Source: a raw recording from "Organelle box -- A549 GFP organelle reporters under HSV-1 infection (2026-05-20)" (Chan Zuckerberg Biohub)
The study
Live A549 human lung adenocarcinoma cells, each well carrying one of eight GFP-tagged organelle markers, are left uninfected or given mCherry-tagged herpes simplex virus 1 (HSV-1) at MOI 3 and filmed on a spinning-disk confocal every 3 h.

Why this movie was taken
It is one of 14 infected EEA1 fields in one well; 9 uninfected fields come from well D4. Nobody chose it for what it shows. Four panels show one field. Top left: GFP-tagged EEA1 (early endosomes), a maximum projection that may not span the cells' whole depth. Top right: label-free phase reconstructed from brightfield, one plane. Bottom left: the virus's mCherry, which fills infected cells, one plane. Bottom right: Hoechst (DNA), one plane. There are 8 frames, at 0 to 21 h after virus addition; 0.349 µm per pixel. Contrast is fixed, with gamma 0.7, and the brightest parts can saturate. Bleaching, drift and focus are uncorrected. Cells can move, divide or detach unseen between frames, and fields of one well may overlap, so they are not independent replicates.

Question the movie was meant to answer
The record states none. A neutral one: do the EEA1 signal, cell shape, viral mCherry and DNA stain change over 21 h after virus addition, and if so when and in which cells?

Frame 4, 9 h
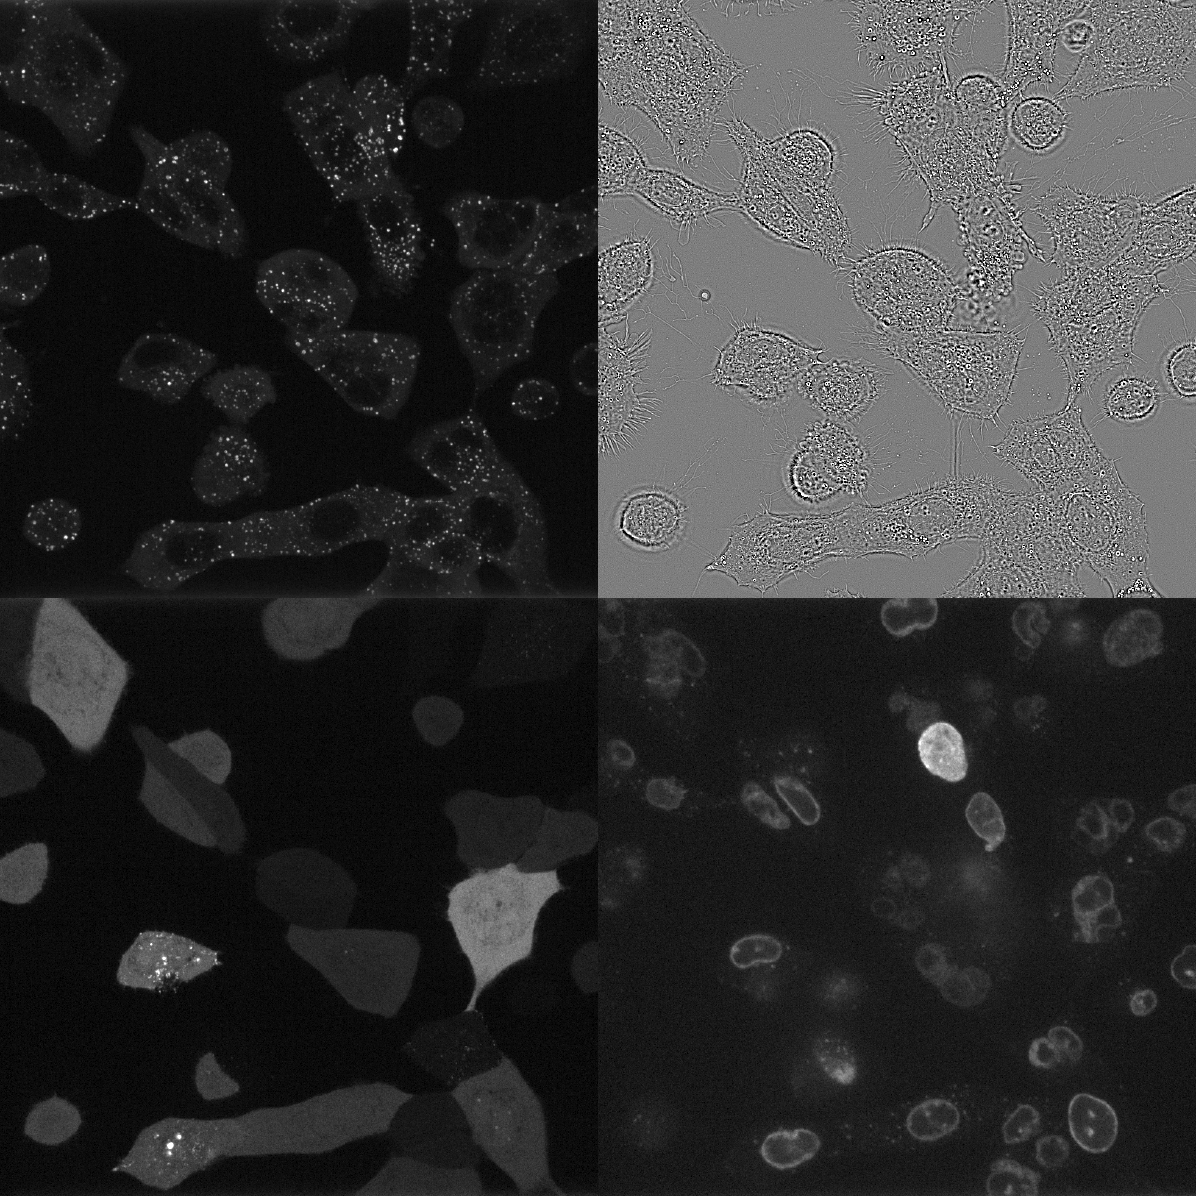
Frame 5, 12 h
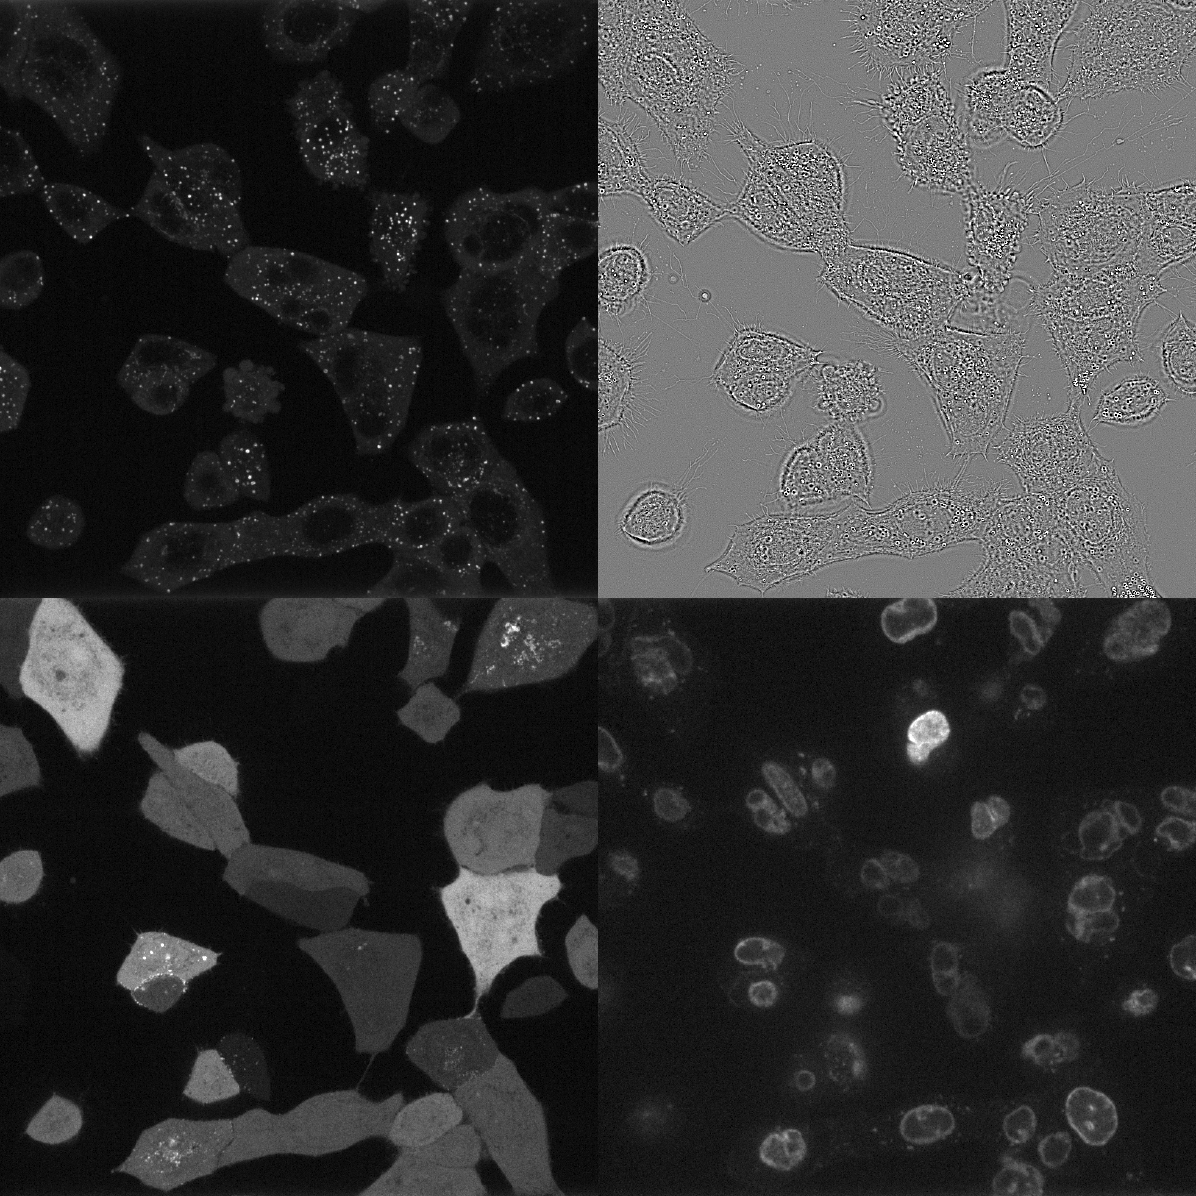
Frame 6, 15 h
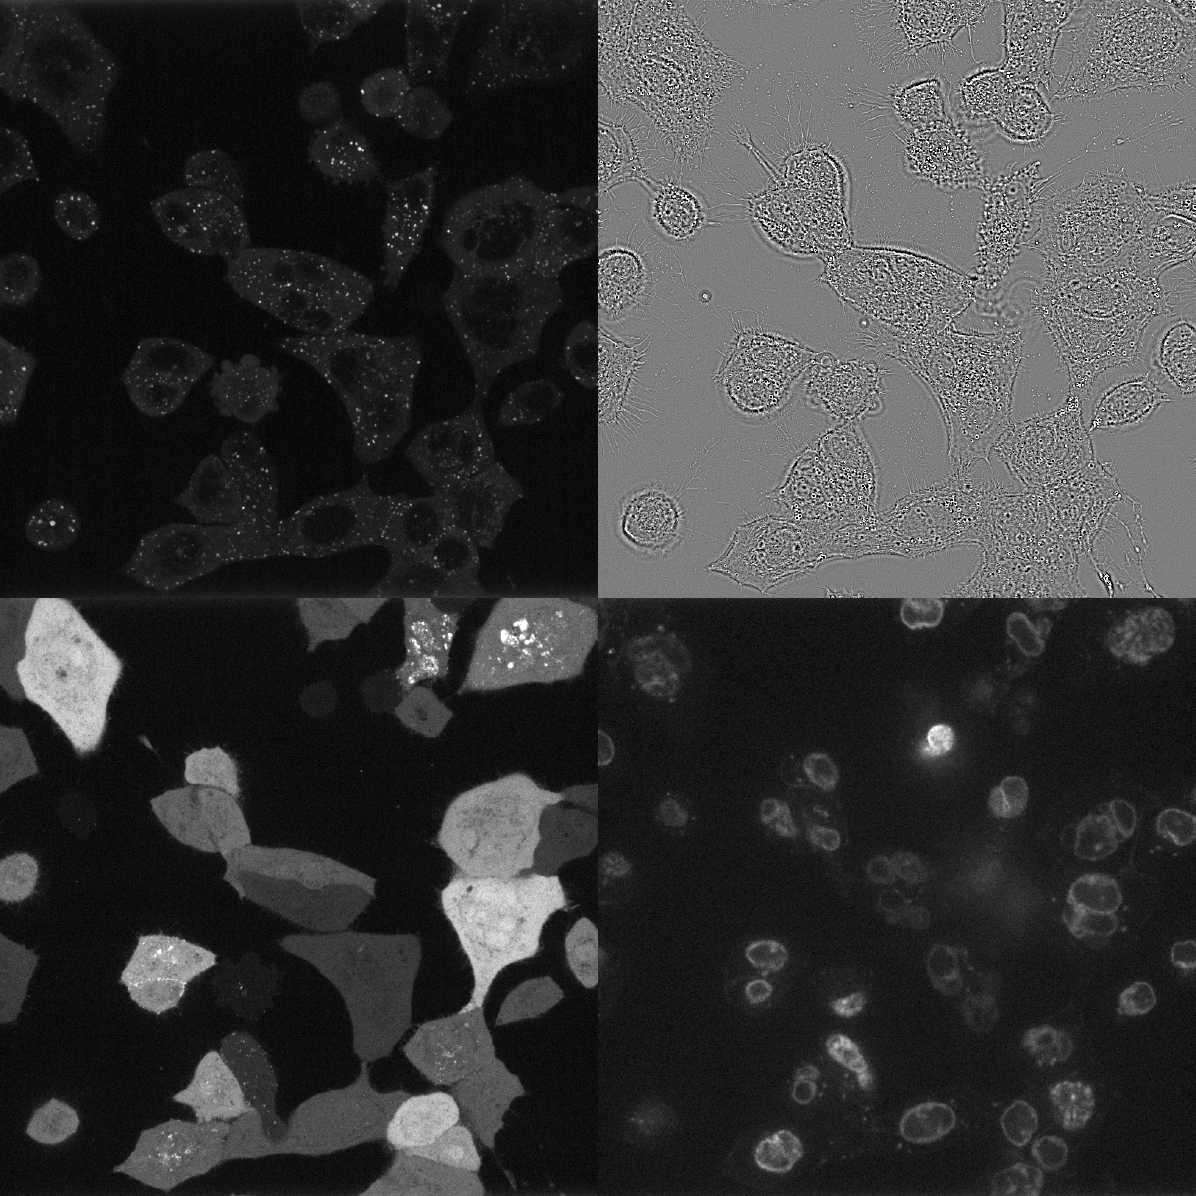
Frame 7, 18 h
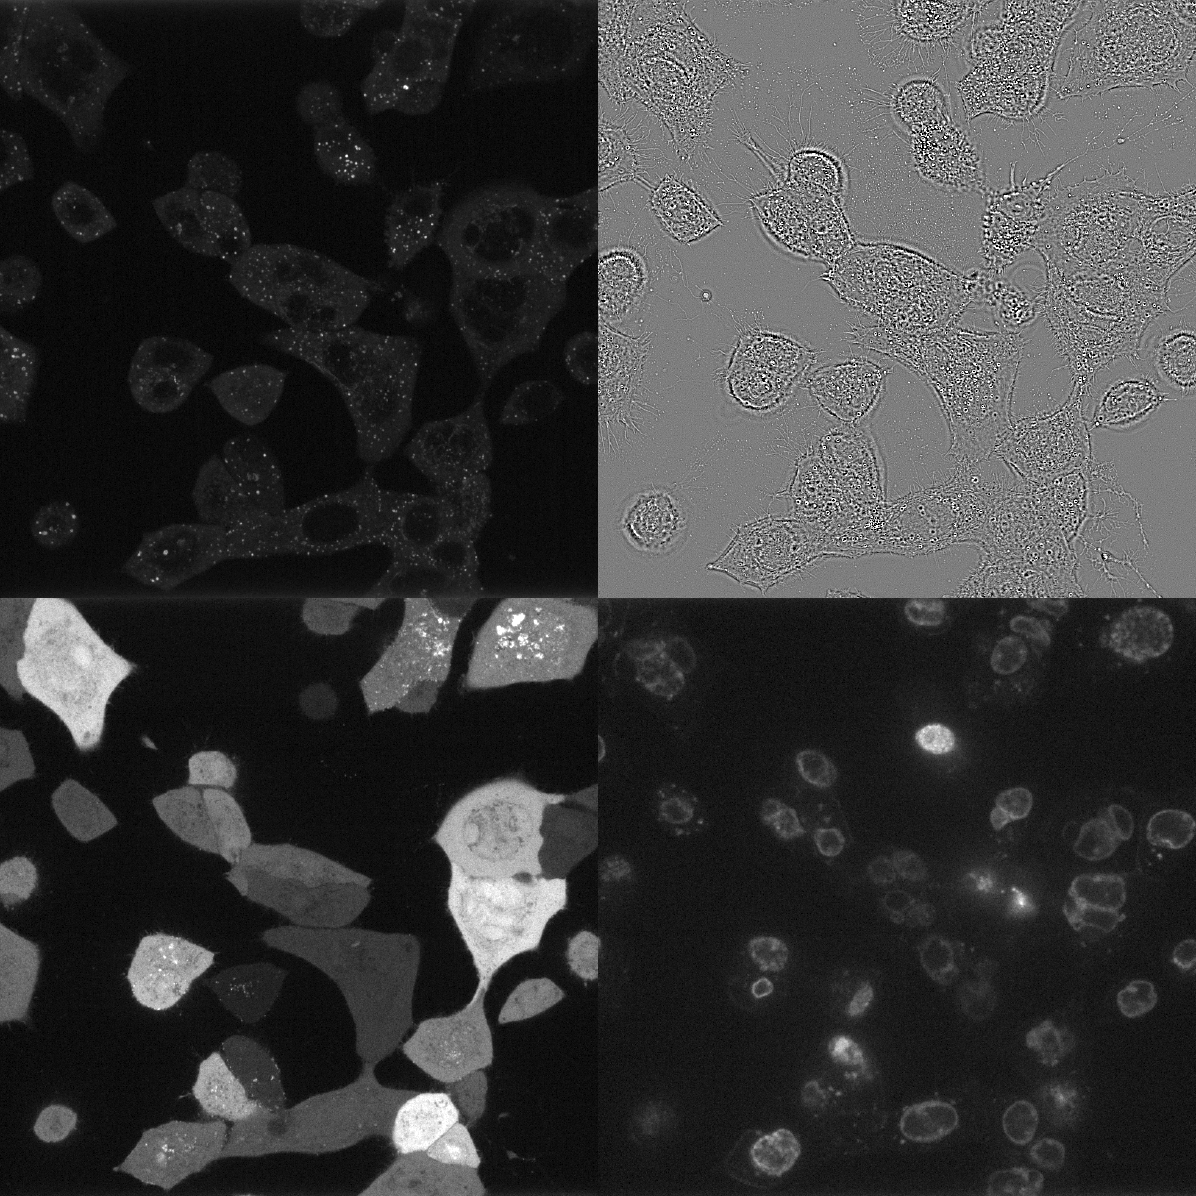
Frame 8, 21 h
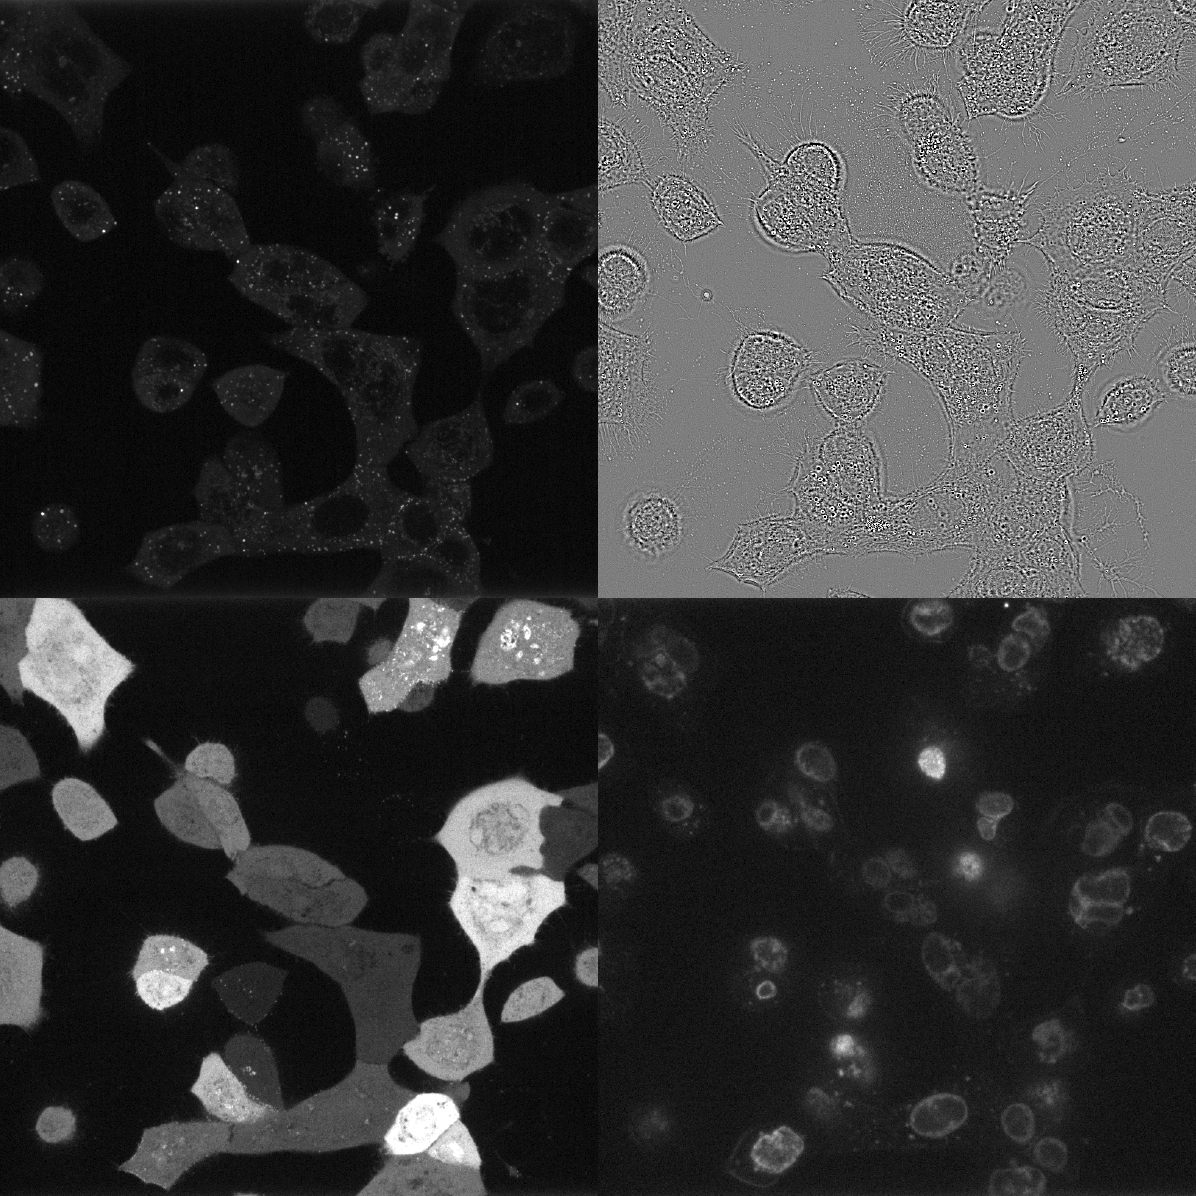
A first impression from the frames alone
A cell covered in blebs at 12-15 h re-spreads by 18-21 h with faint mCherry and EEA1 puncta. Frames: the cell is scalloped with blebs at two time points, then has smooth, angular margins at 18 and 21 h, with low mCherry and a few spots. Knowledge: blebbing comes from cortical contraction and is seen in living HSV-1-infected cells as well as in apoptosis. Inference: the cell either contracted transiently while expression was starting or recovered from an early death programme. A single-time-point assay at 12-15 h would probably have scored it as dying. Its expression stays low throughout, so a strong viral load is not needed for the blebbing.

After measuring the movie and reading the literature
One blebbing herpes-exposed cell later becomes smooth-edged
In a herpes-exposed culture, one shrunken cell covered in bubble-like bulges at 12 and 15 hours had a smooth edge at 18 and 21 hours, while its viral reporter, barely above background at 12 hours, kept rising; one such cell cannot show what caused the change.

What cannot be tested comes first: there is no death, integrity or contractility probe, and frames are 3 h apart. The movie therefore cannot show why this cell blebbed, whether it was ever dying, or whether it bled into one episode of blebs or two.

What is seen is one cell. It is covered by rounded blebs at 12 and 15 h and has a smooth, angular margin at 18 and 21 h. Protrusions fall from 8 and 6 to 2 and 2 and solidity rises from 0.89 to 0.96-0.97; two thresholds agree. GFP is a maximum projection, but single-plane phase shows the same shapes, as does single-plane mCherry at 15 h, so projection could not have made them. Fixed contrast and gamma do not alter outlines in this way. The field moves at most 3 px and no frame is repeated. Same-cell identity is inferred from position, size and marker pattern.

The first reading needs two corrections. The cell does not truly re-spread: area is 362, 450, 412 and 408 µm² at 12-21 h. And contraction and raggedness began by 6-9 h, when mCherry was at background. At 12 h mCherry was weakly above all 200 blank discs, possibly glow from a bright neighbour, and it rises thereafter. Low mCherry does not establish a low viral load, because the reporter measures expression, in one plane.

Repeats are mixed. Of six blebbed or ragged, initially mCherry-negative cells I followed by eye, two smoothed as diffuse mCherry appeared, including the target; one re-blebbed despite mCherry; one smoothed without it; and two stayed without it, one partly smoothing and one keeping knobs. Only the target had whole-cell blebs in two frames and then stayed smooth. Protrusions were denser on mCherry-low edges, but only one of three fields was robust: a higher mask threshold reversed field_C_4_14. Scalloped cells were seen in 0 of 3 uninfected fields, which are confluent and so a poor comparison.

Reversible cortical blebbing in a probably living cell is the best reading (about 65%); reversed apoptosis is possible (about 15%), slow death about 11%. A death-like cell in field_C_4_14 fragmented and shrank instead.

The record has no paper. The nearest opened paper shows vaccinia-induced contraction, blebbing and respreading; live HSV-1 imaging has shown rough surfaces at 16 h. What is left as new is a single HSV-1 example, useful mainly as a caution that blebs at one time point need not mean imminent disintegration.

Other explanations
1. Reversed early apoptosis (anastasis), or viral anti-apoptotic genes rescuing the cell: about 15%. For: shrinkage, blebs, small nuclear signal, then smoothing as reporter rises; recovery after blebbing is known. Against: no fragmentation; 1 of 6 followed cells smooths and 1 partly smooths without diffuse mCherry. Decisive test (caspase reporter) not available.

2. Slow death, blebs lost before lysis: about 11%. For: small cell, movie ends at 21 h, a similar field_C_4_5 cell re-blebs with clumpy DNA. Against: mCherry still rises, outline retained. The one death-like cell, in field_C_4_14, differs: already mCherry-bright, it breaks into many bodies at 18 h and is a shrunken ball at 21 h.

3. Replacement by another cell: about 5%. For: 3 h gaps. Against: position, size, GFP level, eccentric nucleus and central mCherry spots agree at 15 and 18 h.

4. Mitosis or migratory blebbing unrelated to infection: about 3%. The mitotic control cell examined (1 cell) is round, smooth, has a metaphase plate and divides; the target does not.

5. Projection, focus or threshold artefact: about 1%. Single-plane phase and mCherry show the shape too; two thresholds agree.

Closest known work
NEAREST: PMC5425256 (opened, passages). Vaccinia makes cells contract and bleb, peaking about 3 h 40 min, then respread as viral F11 falls; it calls contraction and blebbing frequent in many viral infections. Same: transient blebbing in infected cells. Differs: other virus, known effector, quantified, real area recovery. LEFT AS NEW: only one HSV-1-exposed A549 cell whose blebs are gone within 3 h of clear reporter signal, without area recovery.

PMC6249643 (opened, passages): live HSV-1 in HeLa, MOI 10; cytopathic change from 8-10 h, rough surface at 16 h; vaccinia cells bleb. The passages read describe no loss of blebs in an HSV-1 cell.

PMC6170572 (opened, passages): recovery after apoptotic blebbing and shrinkage. Differs: stimulus washed out, not HSV.

PMC3185536 (opened, passages): HSV-dependent apoptosis and its prevention; blebbing with pro-apoptotic mutants. No recovery in the passages read.

PMC6570482 (opened, passages): HSV-1 single-cell heterogeneity; no blebbing hit. PMC13431605 (abstract only): US3-dependent actin remodelling.

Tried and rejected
- First target segmentation merged with neighbours; replaced by cropped masks.
- Field-wide protrusion count failed as an infected v uninfected comparison: controls scored 0.9-2.4 per 100 µm because gaps in confluent sheets were counted.
- Edge test by local mCherry was repeated without the target, with a higher mask threshold and a higher mCherry cut. At the higher cut: 2.51 v 0.40, 1.12 v 0.46, 0.95 v 0.73. At the higher threshold field_C_4_14 reverses. At later single times counts fall to zero on mCherry-low edges, where little edge remains. My earlier three-field claim is withdrawn.
- 'mCherry undetected at 12 h' withdrawn: weakly above all 200 blanks.
- 'Re-spreading' as area gain rejected.
- Last literature search refused, quota spent.

